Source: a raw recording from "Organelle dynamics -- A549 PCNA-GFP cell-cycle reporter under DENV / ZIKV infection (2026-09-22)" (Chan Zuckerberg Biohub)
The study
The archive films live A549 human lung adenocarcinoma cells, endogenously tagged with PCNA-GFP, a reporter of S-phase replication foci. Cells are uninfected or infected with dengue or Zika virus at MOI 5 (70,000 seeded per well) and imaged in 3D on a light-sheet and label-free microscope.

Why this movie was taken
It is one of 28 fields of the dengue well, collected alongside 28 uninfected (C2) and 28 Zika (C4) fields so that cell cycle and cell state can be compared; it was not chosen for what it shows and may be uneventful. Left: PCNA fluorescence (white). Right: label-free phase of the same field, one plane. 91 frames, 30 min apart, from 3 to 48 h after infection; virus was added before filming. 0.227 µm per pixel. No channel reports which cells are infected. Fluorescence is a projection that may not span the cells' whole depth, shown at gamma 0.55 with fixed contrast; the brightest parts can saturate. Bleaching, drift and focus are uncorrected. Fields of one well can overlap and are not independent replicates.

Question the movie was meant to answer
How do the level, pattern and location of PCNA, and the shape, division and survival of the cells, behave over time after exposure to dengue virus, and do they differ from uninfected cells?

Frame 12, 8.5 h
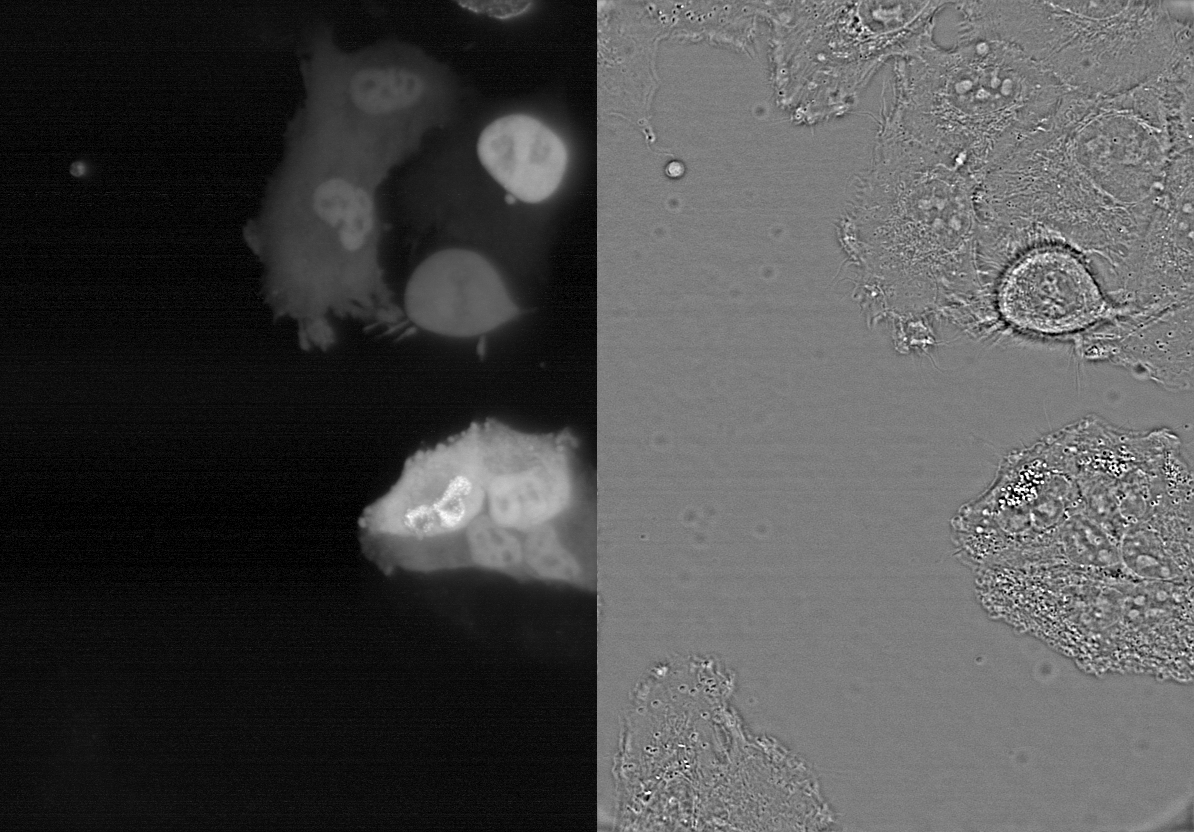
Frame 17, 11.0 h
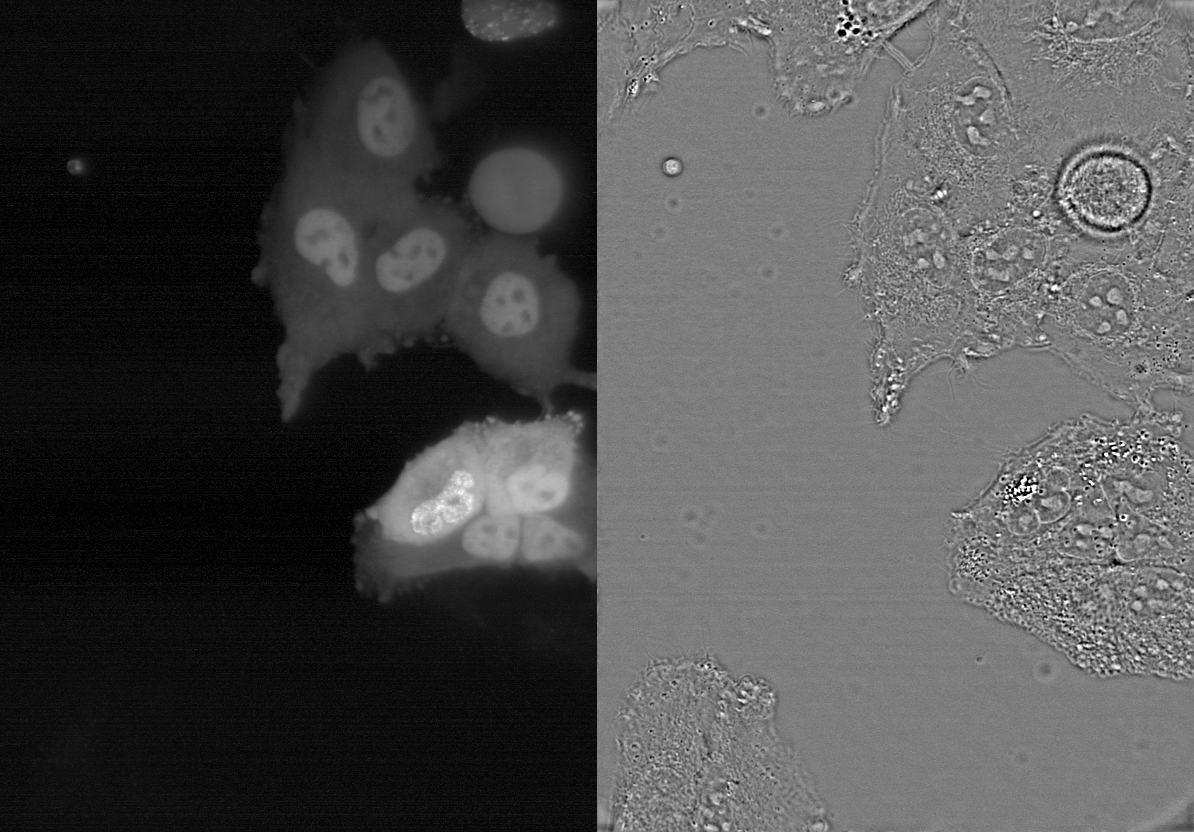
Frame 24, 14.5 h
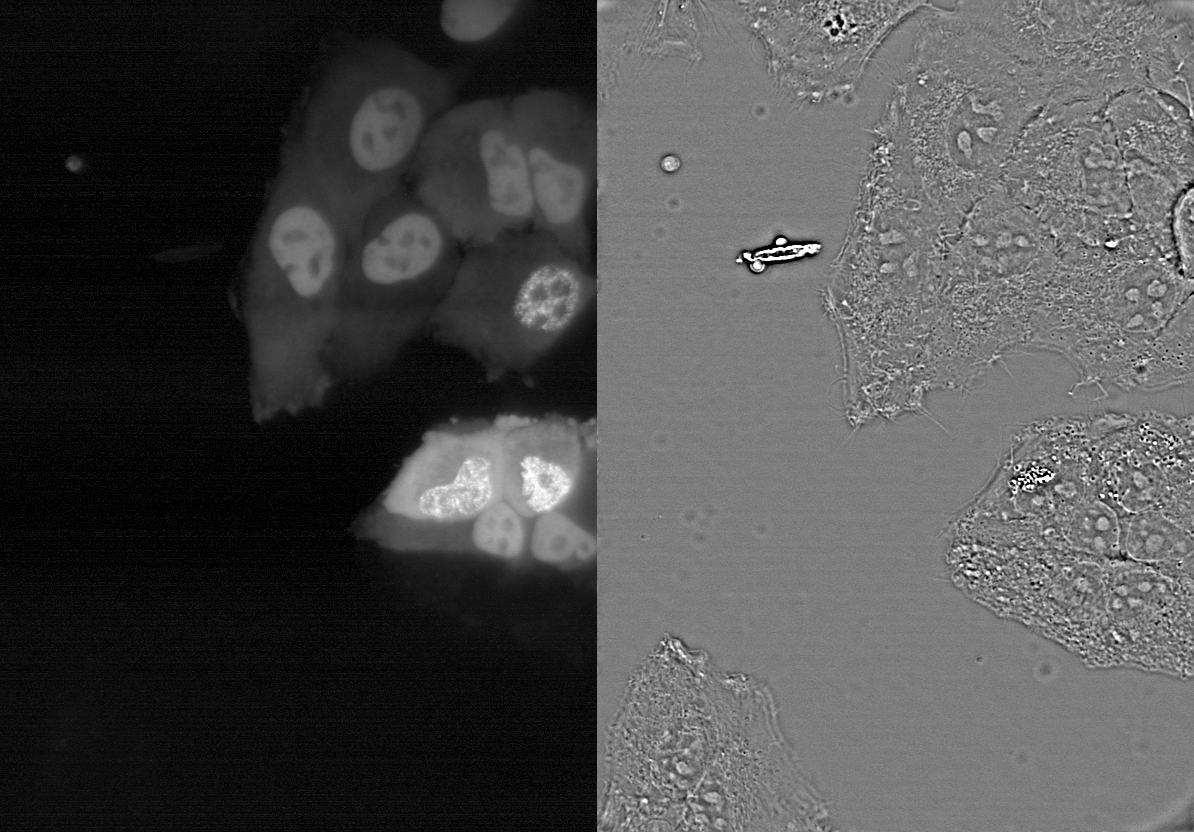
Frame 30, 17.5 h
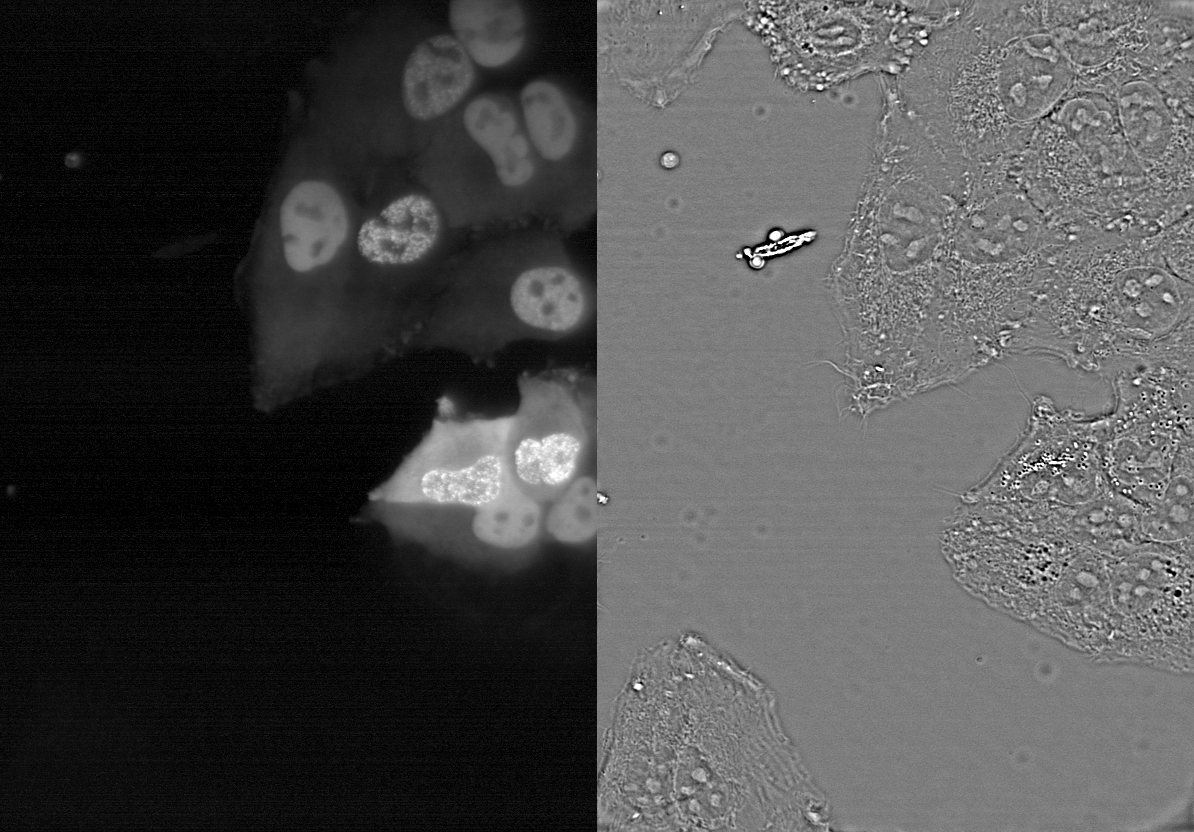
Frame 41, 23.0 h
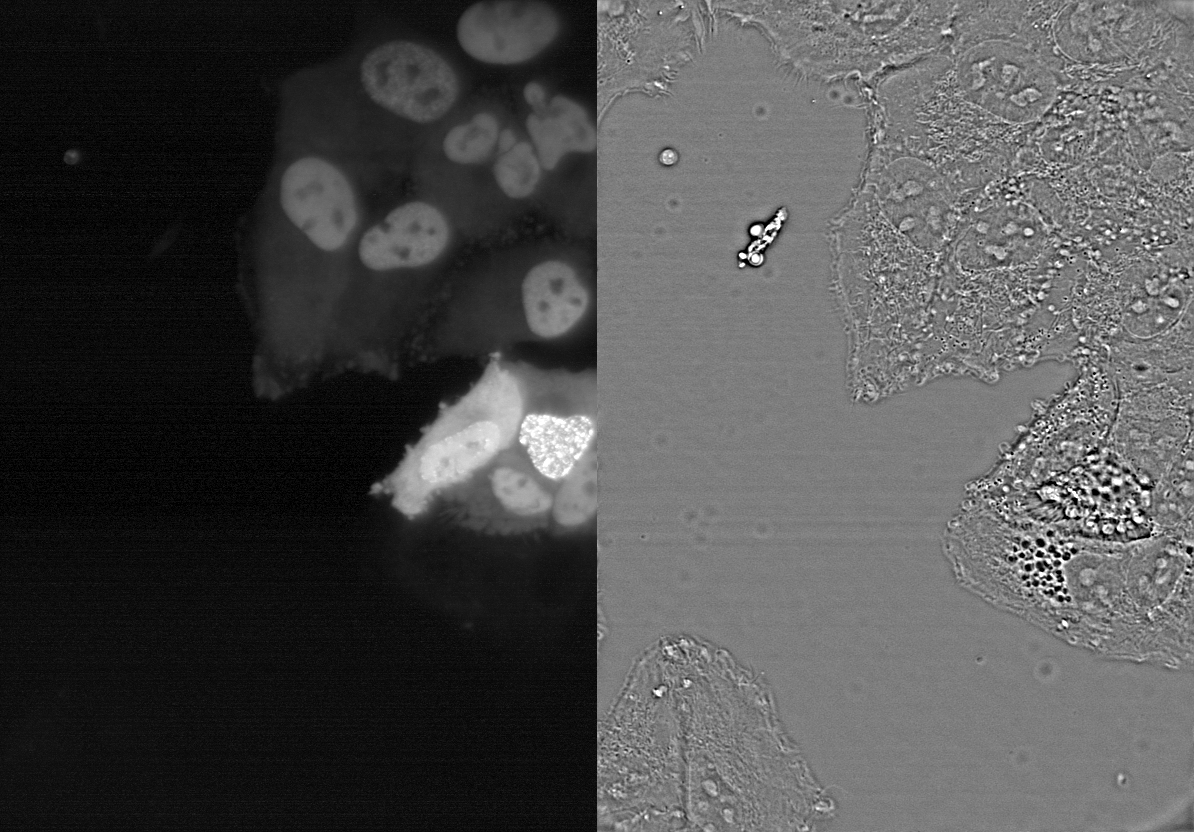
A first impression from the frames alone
Sisters agree on when they die but not on when they replicate. Seen: the 9.0 h sisters enter S about 3 h apart and the 7.5 h sisters differ completely (one near 16.5 h, one not at all), yet each pair contracts within about half an hour, at 24 h and at 29-29.5 h. The two pairs die about 5 h apart although all four cells share one island. Known: in other systems sisters share death timing through inherited protein levels. Inference: death timing was probably set by something shared at or before division, such as viral load in the mother or apoptotic protein levels, and is decoupled from the cell cycle. Contact or a remaining bridge could also do it, since the first pair pulls together as it contracts.

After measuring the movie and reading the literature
Sister cells' matching deaths do not repeat elsewhere
In a dengue-exposed well, two of seven sister pairs followed to both deaths died within half an hour of each other, both in one field, while the other five pairs died 5.5 to 23.5 hours apart, so these movies do not show that sisters share their time of death.

Not tested first: no channel shows infection, no distance-matched neighbour comparison could be made over all fields, and sister deaths in uninfected wells were not measured. Any cause of death timing is therefore open.

A dividing cell hands both daughters nearly the same proteins, and under several drugs sisters die at correlated times. The reader proposed the same for two pairs here, alongside disagreement about replication.

The local facts hold. Both divisions are visible, at 7.5 and 9.0 h. A foci index puts S entry of the 9.0 h sisters at 13-13.5 and 16 h; of the 7.5 h sisters one enters at 16.5 h and the other shows none before dying. The first pair contracts in one frame, 24.0 h; the second at 29.0 and 29.5 h. A third pair survives in both daughters. But two lower-island cells with no division linking them to the first pair die at 23-24 h, and a presumed pair dies about 5 h apart.

As a general statement the claim fails on the count: 2 of 7 watched pairs with both deaths are within 0.5 h, both in this movie, and 5 of 7 are 5.5-23.5 h apart. In field 0008 the daughters of three watched mothers die at 17.5 and 41 h, 17.5 and 39 h, and 23.5 and 36 h. The two dying at 17.5 h come from different mothers, which is what the reader said would refute the idea. Fields 0090 and 0165 give 5.5 and about 11 h. Against my reading, re-pairing within fields leans towards sisters being closer (127 frames against 171 expected, p = 0.14; main alone 1/15), and two more pairs both survive. In 0008, by contrast, the true pairing is tied for the widest possible. A weak inherited part cannot be excluded; a rule can, for these pairs.

Replication timing: 4 of 9 watched dengue pairs disagree clearly, one by only 0.5 h, and in 4 no S phase was noticed in either sister. Two of two uninfected pairs followed also disagree, so this is not a dengue effect in what was counted. Asynchronous daughter decisions are published.

The projection could hide weak foci but not the contractions, which phase shows independently in the main movie. Nearest known work is the cisplatin lineage study, with 93 sister pairs and a neighbour control. Nothing new is established. Best reading: true local observations, most likely coincidence within clustered deaths, possibly helped by contact. The archive's lineage graph could settle it.

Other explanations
Inherited death timing (viral load or apoptotic proteins set by division): for it, 2 of 7 pairs at 0-0.5 h, 2 pairs both surviving, the direction of the pooled permutation, and published sister correlations under drugs; against it, 5 of 7 pairs at 5.5-23.5 h. About 20% as a weak effect, under 5% as a rule. Contact or local signalling: for it, A1/A2 touch and contract together and non-sister neighbours P1/Q1 contract together; against it, Q2 and R1 beside dying cells live many hours longer; distances were not measured. About 25% as a contributor, compatible with coincidence or inheritance. Field-wide imaging event: unlikely, other cells in the same frames survive. Wrong sisters: excluded for A and B, whose divisions and tracks are continuous. S phase governing death: P1 and Q1 die early after S while P2 (no S seen) lives to 41 h, but Q2 (S) lives to 39 h and R2 (no S) dies at 23.5 h; no consistent link.

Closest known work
Nearest: PMC6299096 (opened, passages): a colon cancer cell line under cisplatin; sister times to death correlate, rho about 0.64 over 93 pairs, and unrelated cells at similar distances are less alike in fate. Same question; differs in drug instead of virus, much larger numbers and a distance control missing here. PMC6303304 (opened, passages): leukaemia cells with vincristine, sister time-to-death strongly correlated. PMC6039982 (opened, passages): A549 with yessotoxin, sisters tend to share mode of death; same cell type, mode instead of timing. PMC8703172 (opened, passages): daughters of one mitosis make asynchronous proliferation-quiescence decisions, the same as the S-phase half, without virus. PMC5364389 and PMC10359942 (not opened, abstracts): daughter arrest decided in the mother through p21. Left as new: only that sister death timing under flavivirus exposure was not found in a few searches; nothing established.

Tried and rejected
Tests needed and not run: an infection reporter (none exists), lineages over all 28 fields against distance-matched neighbours (data not available here), sister deaths in uninfected wells (only one control opened, no watched pair with both deaths). Run and inconclusive: exact re-pairing, p = 0.14, low power, with cells alive at frame 91 set to 92 and pair Y left out as the only watched pair in its field. Left out: pair D (D2's death not fixed at the field edge); presumed pairs E (5 h) and the top pair of 0175 (S frames 15 and 30, deaths 68 and 73-74); divisions at the left of 0008, in the lower multinucleate group of 0090 and at the lower edge of 0175, which were not followed. The sample is therefore the pairs that could be followed, not all pairs. Death times in 0090, 0165 and P2 of 0008 rest on fluorescence only. Y2 in 0165 was shrinking and lobed before frame 84, so its gap of about 11 h is less exact. Projection: fluorescence is a projection that may miss part of the depth, so weak foci in A2 or other no-S cells could be hidden and overlapping cells can look in contact; it cannot produce the contractions, which phase shows independently for A, B, P1, Q1, R1, R2 and Q2. No time averaging or excerpting was involved; 0.5 h sampling makes a gap of 0 mean under 0.5 h. An earlier draft called the colon line HCT-type, which I had not read; withdrawn.

